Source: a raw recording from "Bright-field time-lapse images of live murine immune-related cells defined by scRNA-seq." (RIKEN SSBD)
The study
Single live mouse cells were filmed without labels, then isolated by an automated cell picker and profiled by single-cell RNA sequencing, which gave each cell its type. One set covers three cell lines (T cell, leukemia, hematopoietic progenitor), the other primary blood CD4+ T, CD8+ T and B cells.

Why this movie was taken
It is one of many recordings in a collection linking a cell's appearance over time to its sequenced type; it was not chosen for any event. This cell was typed as the hematopoietic progenitor line; the three lines were apparently imaged as a mixture (inferred from the file name). Single panel, greyscale transmitted light, one focal plane, 20x objective (Nikon Ti2-E). Brightness is optical contrast and depends on focus; there is no reporter. 30 frames, 1 min apart, 0 to 29 min. The field is 32 x 32 µm, enlarged 4x from 100 x 100 px (0.08 µm per pixel as shown), with fixed contrast and no averaging. The crop appears re-centred on the cell in each frame, so travel across the dish cannot be read. No treatment or stimulus is recorded; medium, temperature and substrate are unknown.

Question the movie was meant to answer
What do the shape, outline and internal texture of this one cell look like over 29 min, and do they change?

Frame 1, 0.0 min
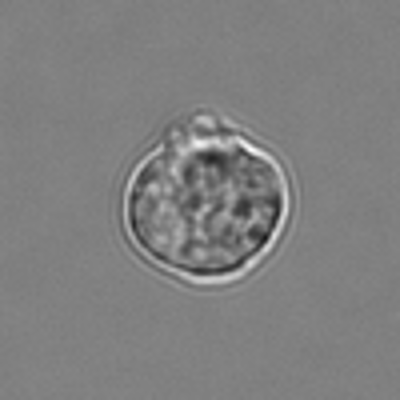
This is a single mouse hematopoietic progenitor-line cell, a blood-forming cell type that normally grows loosely attached or in suspension. Beneath its membrane, a thin actin-myosin cortex pulls the surface tight and rounds the cell. Where that cortex is remodelled, actin can push out ruffles, or pressure can lift the membrane into blebs. In progenitors generally, a large nucleus fills much of the cell, with mitochondria and vesicles crowded around it. With no stimulus recorded, the movie tests how much this surface and interior rearrange spontaneously over half an hour, in a cell whose identity was later fixed by sequencing.

At the start the cell is intact and nearly round, about 13 µm across, and its smooth, continuous edge suggests an evenly tensed cortex around most of the body. The surface is nevertheless polarised: one side carries a knobbly cap about 2 µm high, made of several small lobes. These could be ruffles, small blebs or a uropod-like rear; attached debris is also possible, and a still frame cannot decide. The cytoplasm is coarsely mottled, consistent with many organelles, but without labels the nuclear boundary is not clear and the dark spots, which also depend on focus, cannot be named. No cleavage furrow or general blebbing indicates division or death.

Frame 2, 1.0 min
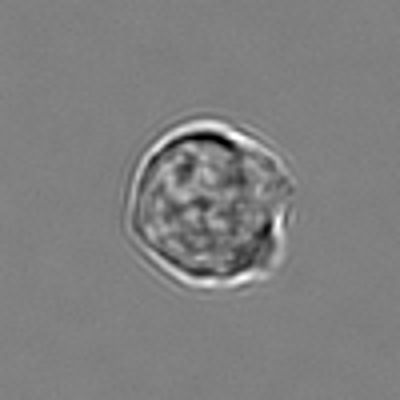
The cell reorganised much of its outline within a minute, without obvious change in size: it is still about 13 µm across. The side that carried the knobbly cap now has a smooth, continuous edge. About a quarter turn away, the cell shows a blunt, pointed bulge beside a sharp notch, with a paler, thin-looking lobe beyond it. Because the bulge runs into the cell body, active membrane is now more likely than stuck debris.

Two explanations remain. The cortex may have pulled in the first lobes while actin-driven ruffling or blebbing began at a new site; in other cells, such protrusions form and retract within tens of seconds to a few minutes. Alternatively, a loosely attached cell may have rolled, carrying one persistent active pole around. The interior mottling is rearranged too, and no spot can be matched confidently, so rotation, organelle movement and focus cannot be separated at one-minute spacing. The rest of the edge stays intact, so this is local remodelling or turning, with no sign of the cell breaking down.

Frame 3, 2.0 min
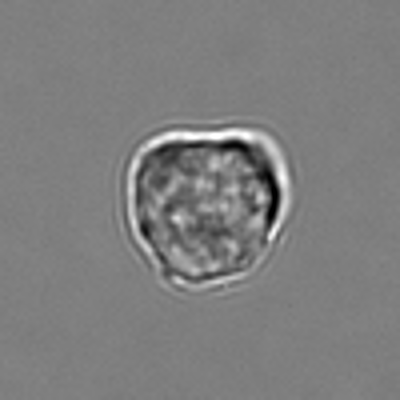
The cell has lost its pointed bulge, notch and pale lobe within one minute, and the side that carried them now has a smooth, convex edge. Active membrane that is drawn back into the body would do this, probably as actin protrusion stops and myosin tightens the cortex there. The cell stays about 13 µm across, so its surface was reshaped without obvious swelling or shrinkage.

Tension also seems to have shifted elsewhere: the neighbouring side, domed a minute ago, is now flat with a shallow dip between two rounded shoulders, and a small kink has appeared on the far side of the body. A stiff cell turning within the focal plane would have kept a prominent pole at its rim, so that version of rolling is now less likely. Turning that carried the pole above or below focus remains possible. The interior is still mottled, but its spots cannot be followed.

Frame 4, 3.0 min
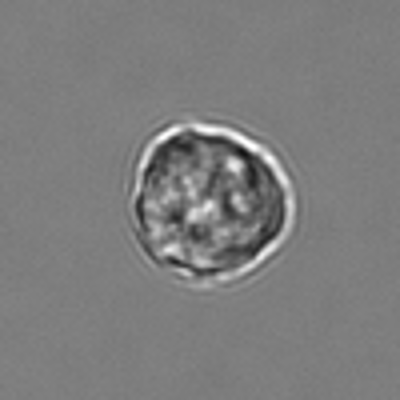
The cell has rounded up further: the shallow dip between its two shoulders has largely filled out, as expected if cortical tension evened out and internal pressure pushed the membrane back outward. It is still about 13 µm across, so it has changed shape without obvious swelling. A flatter stretch now runs obliquely between a rounded shoulder and a blunt corner. The cortex may have relaxed at one place and tightened at another, or the whole cell may have turned by roughly 30 to 40 degrees, carrying the flat side round.

The small kink on the opposite side stays in nearly the same place, which favours local remodelling. It is weak evidence, because a kink can re-form and the neighbouring edge has changed too. Inside, a finer-textured crescent now lies beneath the blunt corner, with coarser, brighter patches inward. Organelles may have been displaced from that edge, but a focus change could also sharpen the mottling. No new large protrusion is visible.

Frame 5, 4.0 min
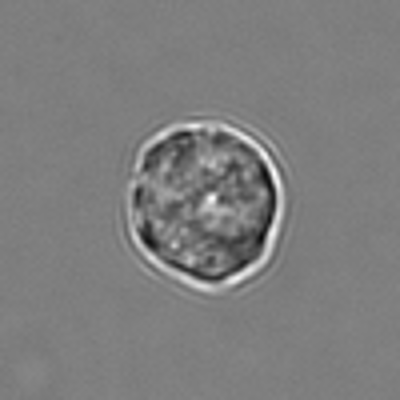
The cell's surface is still rearranging within a minute. The oblique flat side has become a smooth, convex arc, and the adjoining blunt corner is gone, as if pressure had pushed the membrane out where the cortex relaxed. A quarter turn away, two flatter stretches now meet in a low, blunt point, probably where cortical tension or a local attachment shapes the edge. The cell is slightly longer along that axis but still about 13 µm across.

Whole-cell turning is now harder to dismiss. The new point faces a small break in the rim, much as the old corner faced the kink, so a quarter turn could explain both. The interior does not confirm this: the coarse bright patches have given way to finer mottling and one compact central spot, with no clear matches. Organelle movement, rolling or refocusing could each do that. The rim is intact, with no furrow or large bleb.

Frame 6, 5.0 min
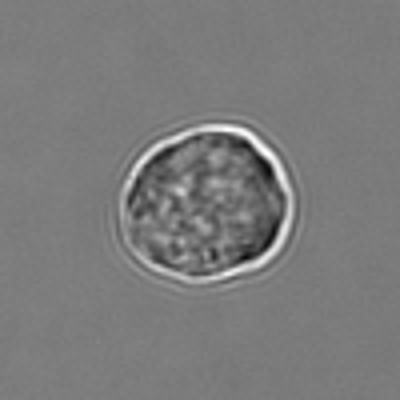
The cell has changed which way it is elongated while keeping its size: its long axis, still just under 14 µm, now lies roughly at right angles to its direction a minute ago. The cortex probably squeezed along the old axis while pressure pushed the sides outward. A near-quarter turn of an already oval cell would look similar.

Local reshaping gains some support. The low point persists, blunter and only slightly shifted, and a small dark spot just inside it also seems to have stayed, although matching one spot is tentative. Nearby, a convex flank has become a flat-to-slightly-indented stretch between two shoulders, perhaps where cortical tension rose or a ruffle drew back.

The rim has lost its earlier small breaks, which were therefore transient folds or focus effects rather than lasting damage. The compact central spot is gone, and the mottling looks more even, with a smoother zone along one side. That zone could be nucleus or organelle-poor cytoplasm, but tilting or refocusing could also produce it.

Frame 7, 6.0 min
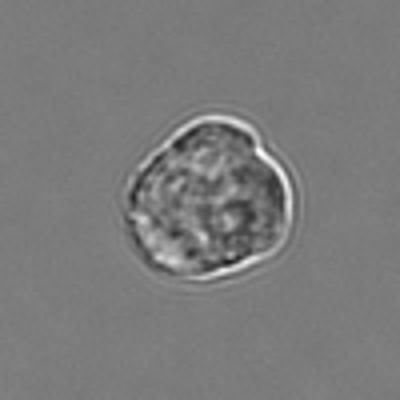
The cell has set off a broad, rounded lobe, about 7 µm across at its base, while its overall span stays near 13 µm. A sharp notch marks one side of the lobe, close to where the edge was only slightly flattened a minute ago, and a shallow dip marks the other. The lobe's tip lies only about 0.5 µm beyond the previous outline, whereas the edges flanking it have drawn in by roughly 0.5 to 0.8 µm. Constriction at the base, probably by myosin in the cortex, therefore shaped the lobe at least as much as outward pressure on weaker membrane. Mottled cytoplasm fills the lobe, whereas fresh blebs are typically clear. The uneven constriction gives no good evidence of division.

Next to the previously low point, the flat flank persists, which favours local reshaping over simple in-plane turning. On the side opposite the notch, the bright rim has given way to a dark edge with a small nick and pale patches inside. The cell may be thinning or ruffling there, but tilt or defocus could look similar. This recalls the notch and pale lobe at 1 min, so such surface changes recur, or one active pole has come back into view. The interior spots still cannot be matched.

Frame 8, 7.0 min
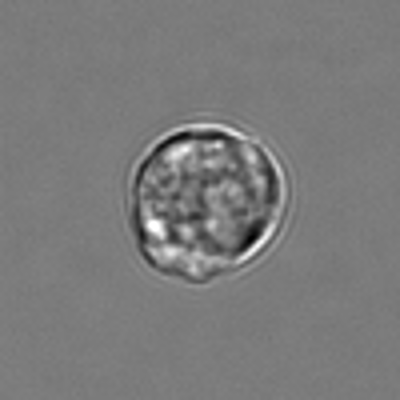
The cell has drawn its broad lobe back in and rounded up. Where the lobe and its deep notch stood, the edge is now a smooth arc, with only a faint break in the rim close to the old notch. Contraction of the cortex under the lobe, with the constriction at its base relaxing, would do this. A lobe that came and went within about two minutes argues further against division. The cell's outline has narrowed from about 13 to just over 12 µm, partly because the lobe is gone. The bright rim has weakened overall as well, so a focus change may explain the rest; extra height or volume loss cannot be inferred from this alone.

The opposite side stays active. Its pale margin has extended around the edge and now carries a small, blunt nub, under 1 µm high, suggesting a thin ruffle or small bleb over organelle-poor cytoplasm. The nub, a change of outline, is the firmer sign. The dark edge itself is weaker evidence for a lasting active pole, because the rim has tended to be brighter toward the other side since the start, as uneven optics would make it. The interior shows stronger bright and dark patches, which greater thickness or refocusing could produce.

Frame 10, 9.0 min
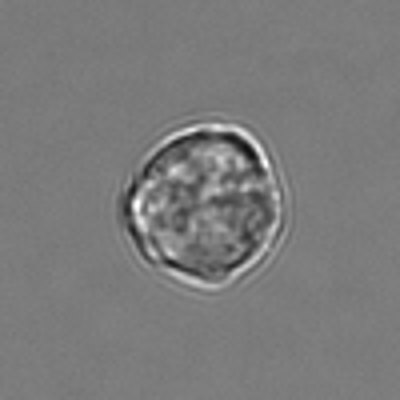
The cell has drawn in the small nub and then reshaped the same region into a broader corner. By 8 min that edge was a smooth arc and the outline nearly circular, about 12 to 12.5 µm across. By 9 min two flattened flanks meet there in a blunt point and the cell is about 13 µm across. Cortical tension probably evened out, then rose unequally again, though a local attachment could also hold the point.

The pale, dark-edged margin has stayed on the same side of the cell. It is narrower, because the stretch that bore the nub has regained a bright rim, and its centre has shifted by only about 30 degrees since 7 min. It now ends in a step where it meets the ordinary rim, as a thin ruffle or membrane fold would. Withdrawal of one end fits better than travel of an active zone around the cortex, though a small turn of the cell is possible.

The strong interior patches had already softened at 8 min while the cell was still compact, which weakens my earlier suggestion that greater thickness produced them. Organelle movement, rolling or focus remain possible.

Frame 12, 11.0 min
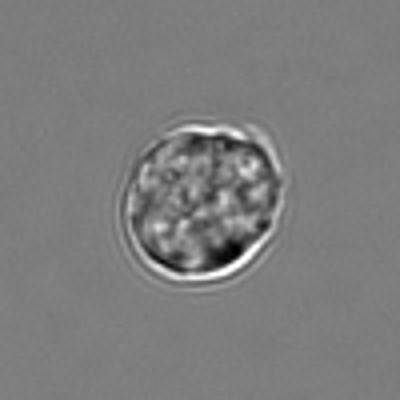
The cell took its most elongated shape so far and then only partly rounded up. At 10 min it was a lopsided oval of about 11.5 by 14 µm. Its blunt point had gone, and a rounded flank met a pale, thin-looking margin at a small step. Inside, a dark arc enclosed a smoother, off-centre region about 8 µm across, beside a crescent of finer-grained material. This is probably the nucleus, displaced to one side of organelle-rich cytoplasm, although a fold or focus effect could draw a similar arc.

By 11 min the body is rounder and the arc has been lost to coarse mottling, most likely through tilting or a focus change. A low, pale fold now extends the cell on the side roughly opposite the old step, next to a shallow dent, so the outline still spans about 12 by 14 µm with the fold included. Thin membrane has thus appeared at another site. A dark patch beneath the rim seems to persist, shifted by about 20 degrees. If it is the same structure, simple in-plane rolling cannot explain the larger change in the fold's position and local ruffling fits better, but a match of one patch is tentative.

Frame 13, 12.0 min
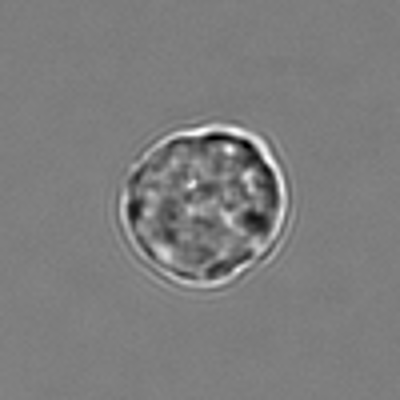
The cell has flattened out its pale fold and become rounder, about 12.5 by 13.5 µm, compared with about 12 by 14 µm a minute ago. The thin membrane was probably drawn back or pushed out into the ordinary rim. In its area a low, rounded shoulder about 6 µm wide now lies between two shallow dents, as if pressure lifted a stretch of cortex between tighter spots. One dent is close to the dent seen at 11 min, which favours local remodelling, though it may have re-formed.

About a third of the way round the cell, the flank that lay over the large dark patch was smooth before and is now slightly indented. The patch has given way to a thin band, while a separate dark patch lies deeper along the neighbouring side and another hugs the far rim. Organelles may have shifted, but rolling or refocusing could do the same. None of the present patches can be identified securely with the earlier one, so they cannot tell turning from local change.

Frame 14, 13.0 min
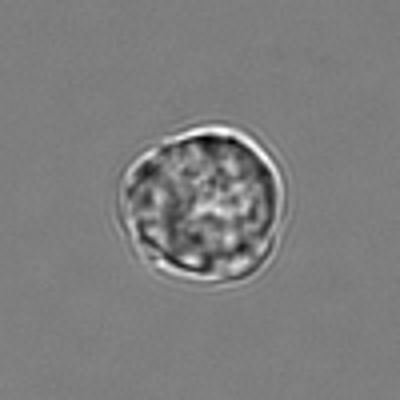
The cell has pushed thin, active membrane out again, on the flank that was slightly indented a minute ago. There a convex, dark-edged margin about 5 µm long now encloses pale, apparently organelle-poor cytoplasm. Pressure may have lifted a clear bleb where the cortex weakened, or actin may have spread a low ruffle. Next to it, a dark curved line about 6 µm long runs just inside the paler rim, probably a membrane fold. The surface activity therefore spans much of one side.

The opposite side has smoothed: its shoulder persists as a broader arc and its dents are shallower, while a neighbouring stretch has flattened. One dent and the step beside the pale margin may both have shifted the same way round the cell, so a small turn is possible. In-plane turning alone would not create the new pale margin, although tilt could bring it into view. The cell is still about 13 µm across, slightly narrower along one axis, and the mottling again cannot be matched.

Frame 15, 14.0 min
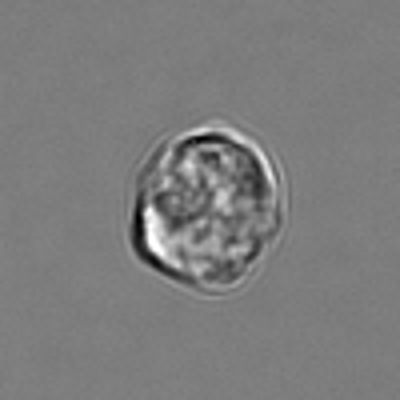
The cell has concentrated its surface activity into a broad margin beside the earlier fold, where a thick dark edge about 8 µm long now backs a bright, smooth crescent about 5 µm long. This looks like membrane lifted away from the mottled cytoplasm, as in a shallow bleb filling with organelle-poor fluid or a ruffle standing up, although tilt could strengthen its contrast. The edge continues into a fainter double rim along the next flank, so thin membrane probably extends further round.

The flank that held the pale margin at 13 min is now notched beside a rounded, mottled lobe. That margin may have drawn in or filled with cytoplasm, but a turn of about 90 degrees could have carried it to the new site, with the old fold becoming the double rim. The unmatched interior cannot decide.

The cell has also changed its elongation, to roughly 12 by 13.5 µm with the long axis across the earlier, slightly longer one. This fits redistributed cortical tension, or that same turn, rather than clear swelling.

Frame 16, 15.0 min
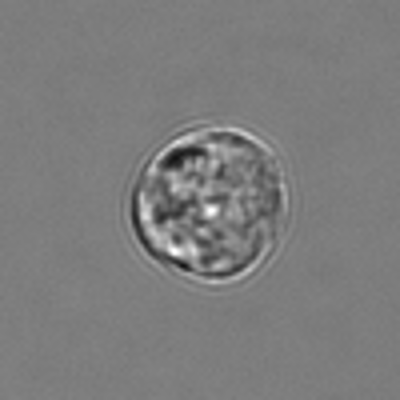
The cell has pulled itself back into an almost perfect circle, about 12.4 µm across, after being roughly 12 by 13.5 µm a minute ago. Cortical tension probably evened out, shortening the long axis and pressing out the notch and mottled lobe, whose flank is now a smooth arc with only a faint inner line. Similar compact rounding came at 7 to 8 min, so the cell moves between lopsided and rounded states.

The broad active margin is weaker. Its dark edge is thinner, and mottled material now reaches into much of the bright crescent, as when a shallow bleb refills or a ruffle settles, though a focus change could also thin it. A small kink at one end may be where it is still being drawn in. The edge keeps its position, but that says little about turning: dark edges also lay on this side at 6 to 9 min, so part of the contrast probably comes from fixed optical shading. A dark arc about 4 µm long now lies beneath the neighbouring flank, perhaps an infolded membrane or organelle cluster, but it cannot be matched securely.

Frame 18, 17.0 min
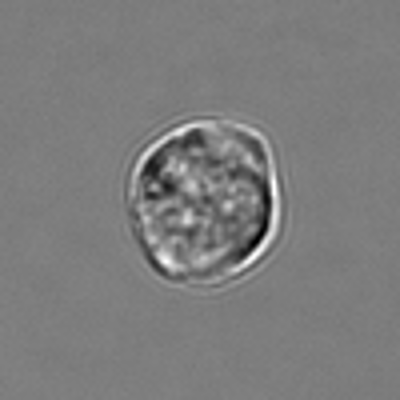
The cell stayed compact to 16 min, about 12 by 12.5 µm, then became lopsided within a minute, reaching about 12 by 13.2 µm at 17 min. One flank has flattened between two blunt corners while the cell lengthened roughly parallel to it. Cortical tension probably rose along that flank, pressing cytoplasm toward the ends, though a local attachment or tilt could also flatten it. A thick dark band about 7 µm long now lines this flank and continues inward as an arc around finer-textured material. That might be the edge of the nucleus, as suggested at 10 min, or a fold.

The earlier active margin had lost its thick dark edge by 16 min, but a shorter dark edge and bright crescent now lie at nearly the same site. Ruffling or blebbing may recur there, or refocusing may have hidden and restored one structure. Because this side has repeatedly carried the darker edge, optical shading probably adds to it. Dark patches also stay beneath the neighbouring flank, tentatively favouring local reshaping over a large turn.

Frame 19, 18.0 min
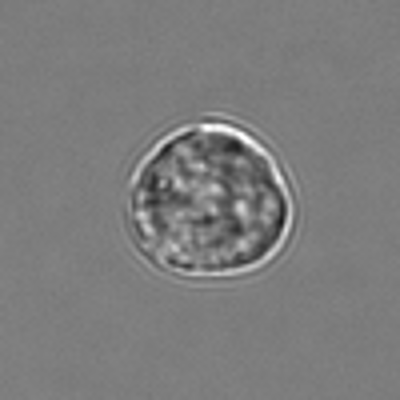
The cell has swapped its long axis within a minute, from about 12 by 13.2 µm to about 13 by 12.3 µm, by pushing out the flank that was flat at 17 min. That flank is now a broad, rounded shoulder, while the neighbouring corner has become a slanting stretch with a shallow dent and one end of the old long axis has flattened. Cortical tension probably eased along the flank and rose beside it, so pressure moved cytoplasm sideways without obvious swelling.

A bright spot set among dark patches stays beneath the opposite flank, shifted by less than 1 µm, and a rim break remains near its former place. Both matches are tentative, but they favour local reshaping over a large in-plane turn.

The thick dark band under the flank has thinned and its inward arc is gone, so the arc is weak evidence for a nuclear edge. The recurrent active margin has again lost its dark edge and bright crescent, through flattening, tilt or refocusing.

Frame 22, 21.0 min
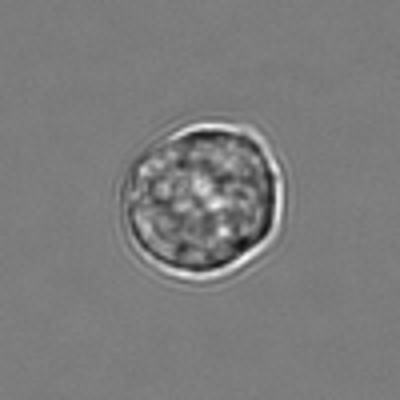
The cell passed through protrusion, angular tension and a softer outline in three minutes. At 19 min it lengthened to about 13.4 µm, narrowing at one end, while the opposite edge extended into a pale lobe beside a doubled rim, as a low bleb or thin membrane fold would. By 20 min that pale lobe had gone. Two flattened flanks now met in a blunt point, probably where cortical tension rose unequally. By 21 min the point had rounded off, but the cell was still slightly oval, about 12 by 13.5 µm. One flank stayed flattened over a dark patch, and on nearly the opposite side the bright rim faded along a new flat stretch, through thinning, tilt or optical shading.

A compact bright spot appeared near the edge at 19 min, and two lay on that side at 20 min. They could be refractile vesicles or lipid droplets. Their shift, with the flat edge and corner, allows a modest turn of the cell, but by 21 min neither could be followed, so rolling, transport and focus remain unresolved.

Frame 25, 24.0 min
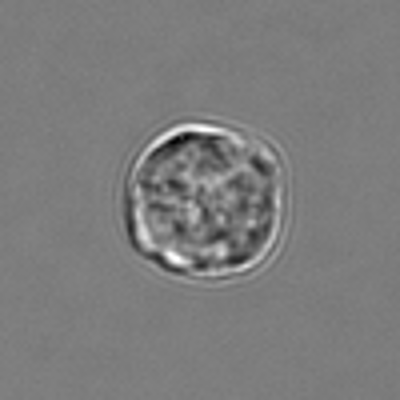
The cell squeezed one flank, released it and protruded elsewhere, and its active margin then appeared at another site. By 22 min one flank was slightly indented beside a blunt corner, probably where cortical tension had risen. By 23 min that flank had rounded out, and roughly opposite, a low, dark-edged lobe about 6 µm long enclosed a bright, pale crescent between two notches, like a shallow bleb or ruffle. It rose where the rim had faded at 21 and 22 min. Membrane thinning may have come first, but this side has carried the dimmer edge through much of the recording, so the fading alone cannot show it; the notches and changed outline are firmer evidence for the lobe.

By 24 min that site was a smooth rim backed by a dark band. A similar margin, now split by a notch into two shallow lobes, lay about a quarter turn round. The active cortex may have travelled, or the cell may have turned: dark patches elsewhere permit a turn in the same direction, but by unequal amounts. A faint rim over a small dark spot marks another possible fold. The cell remains about 12 µm across and intact, without a furrow.

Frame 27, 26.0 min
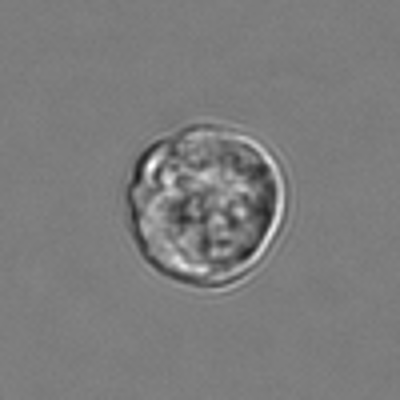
The cell has spread its surface activity from a local margin to nearly half its circumference. At 25 min, the flank beside the two shallow lobes became ragged and beaded next to a sharp notch, probably as the cortex folded unevenly. By 26 min it had swelled into a dark-edged lobe about 4 µm long with a bright crescent, notched off from a broader, lower shoulder. Blebbing or ruffling would do this. On the neighbouring side, a stretch of rim faded at 25 min and gained a dark edge by 26 min. This resembles 21 to 23 min, but two cases on the dimmer side of the cell are weak evidence that thinning comes first.

The opposite half became a smooth arc over a dark band, without the faint rim seen at 24 min. Notch and band moved the same way between 24 and 25 min, so partial turning is possible, although the mottling does not visibly follow it. Between 25 and 26 min the band kept its place, but that may partly reflect fixed shading. The new lobe and its bounding notches, which change the outline itself, are better evidence of local remodelling. The cell remains intact, slightly longer at about 12.4 by 13 µm, and the mottling still cannot be matched.

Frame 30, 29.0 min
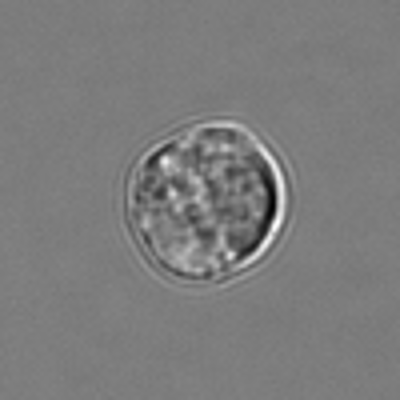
The cell ended the recording with angular tension, protrusion and partial rounding in successive minutes. By 27 min it had absorbed the separate lobes of its active side, where two straightened flanks now met in a blunt point, as if the cortex had tightened along both. By 28 min the point had become a low lobe beside a shallow notch, probably as pressure lifted a weaker stretch. By 29 min the lobe had merged into a smooth arc, leaving a dip nearby, and the cell was again about 12.5 µm across.

The dark band under the opposite rim was lost at 27 min, returned as patches at 28 min and became an arc about 8 µm long by 29 min. Organelles may have gathered there, but tilt, focus or optical shading could cause this.

Over 29 min, this progenitor repeatedly reshaped its surface while its projected area stayed within about a tenth of its mean, with no division or breakdown. Its interior texture was no more alike from one minute to the next than between distant times, even when allowing for any turn within the focal plane. In-plane turning of a fixed interior is therefore not enough to explain the changes, but label-free images cannot separate organelle movement from out-of-plane rolling or focus.

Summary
A progenitor cell's outline is set by the balance between its contractile actin-myosin cortex, internal pressure and membrane protrusion. Here that balance appeared to shift within a minute, again and again. At 0 min the cell was nearly round, with a knobbly cap on one side. The cap was gone by 1 min, and a bulge and notch present elsewhere at 1 min were gone by 2 min. The long axis switched between 4 and 5 min, a broad lobe was set off at 6 min, mainly as the edges beside it drew in, and the cell rounded by 7 to 8 min.

Similar changes followed: low margins, folds or lobes at 9 to 14, 17, 19, 23 to 26 and 28 min, the most elongated shape at 10 min (about 11.5 by 14 µm), and compact states near 8 and 15 to 16 min. The outline stayed about 11.5 to 14 µm across, without a furrow or breakdown. Blebbing, actin ruffling and uneven cortical contraction are probable causes, but none was measured, and rolling out of the focal plane may have contributed. No stimulus was recorded, so the changes appear spontaneous. In other cells a bleb expands for about 10 to 30 s and retracts over 1 to 2 min (PMC4632591), so one image a minute would miss much of any such event.

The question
The movie answers partly. The outline answer is clear: this is a compact, roughly round cell whose edge changes repeatedly, from the capped circle at 0 min to an oval at 5 min, a longer oval at 10 min, near-circle at 15 min, flat-sided body at 17 min and rounded cell with a dip at 29 min. The 6 to 7 min pair shows a lobe disappearing within a minute.

The interior is coarsely mottled throughout, and its pattern is not recognisable from one minute to the next, even allowing for any turn within the focal plane. The same comparison recognised the interior in over a third of the minute-to-minute steps in a T-line cell of the same collection. Simple in-plane turning is therefore not enough to explain the change here; organelle movement, out-of-plane rolling and focus cannot be separated, and the nucleus was never securely identified. One cell cannot show whether this behaviour is typical of progenitors.

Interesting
1. The cell repeatedly goes from elongated to near-round (5 to 8, 10 to 13, 14 to 15 and 25 to 26 min). Confidence is high for the shape changes, but no rhythm was found: elongation in one minute does not predict the next, and no period stands out from chance. Tension may fluctuate irregularly or faster than the sampling. Imaging every few seconds, with and without myosin inhibition, would test this.

2. The rim is brighter on one side for most of the movie, and other recordings each have their own favoured side. Uneven optics probably contribute, so dark edges, bands and pale crescents alone are weak evidence for an active pole or against turning. This also weakens the two cases (21 to 23 and 25 to 26 min) in which the rim faded before a margin rose. Confidence that thinning precedes protrusion is low; lobes and notches that change the outline are firmer. Actin and membrane reporters in three dimensions would help.

3. The outline is slightly smaller late than early (mean projected area about 132 µm² in the first ten minutes, 127 µm² in the last ten). Area follows rim brightness, which depends on focus, and once that is allowed for no trend with time is resolved. A real loss of volume is not shown; volume imaging would decide.

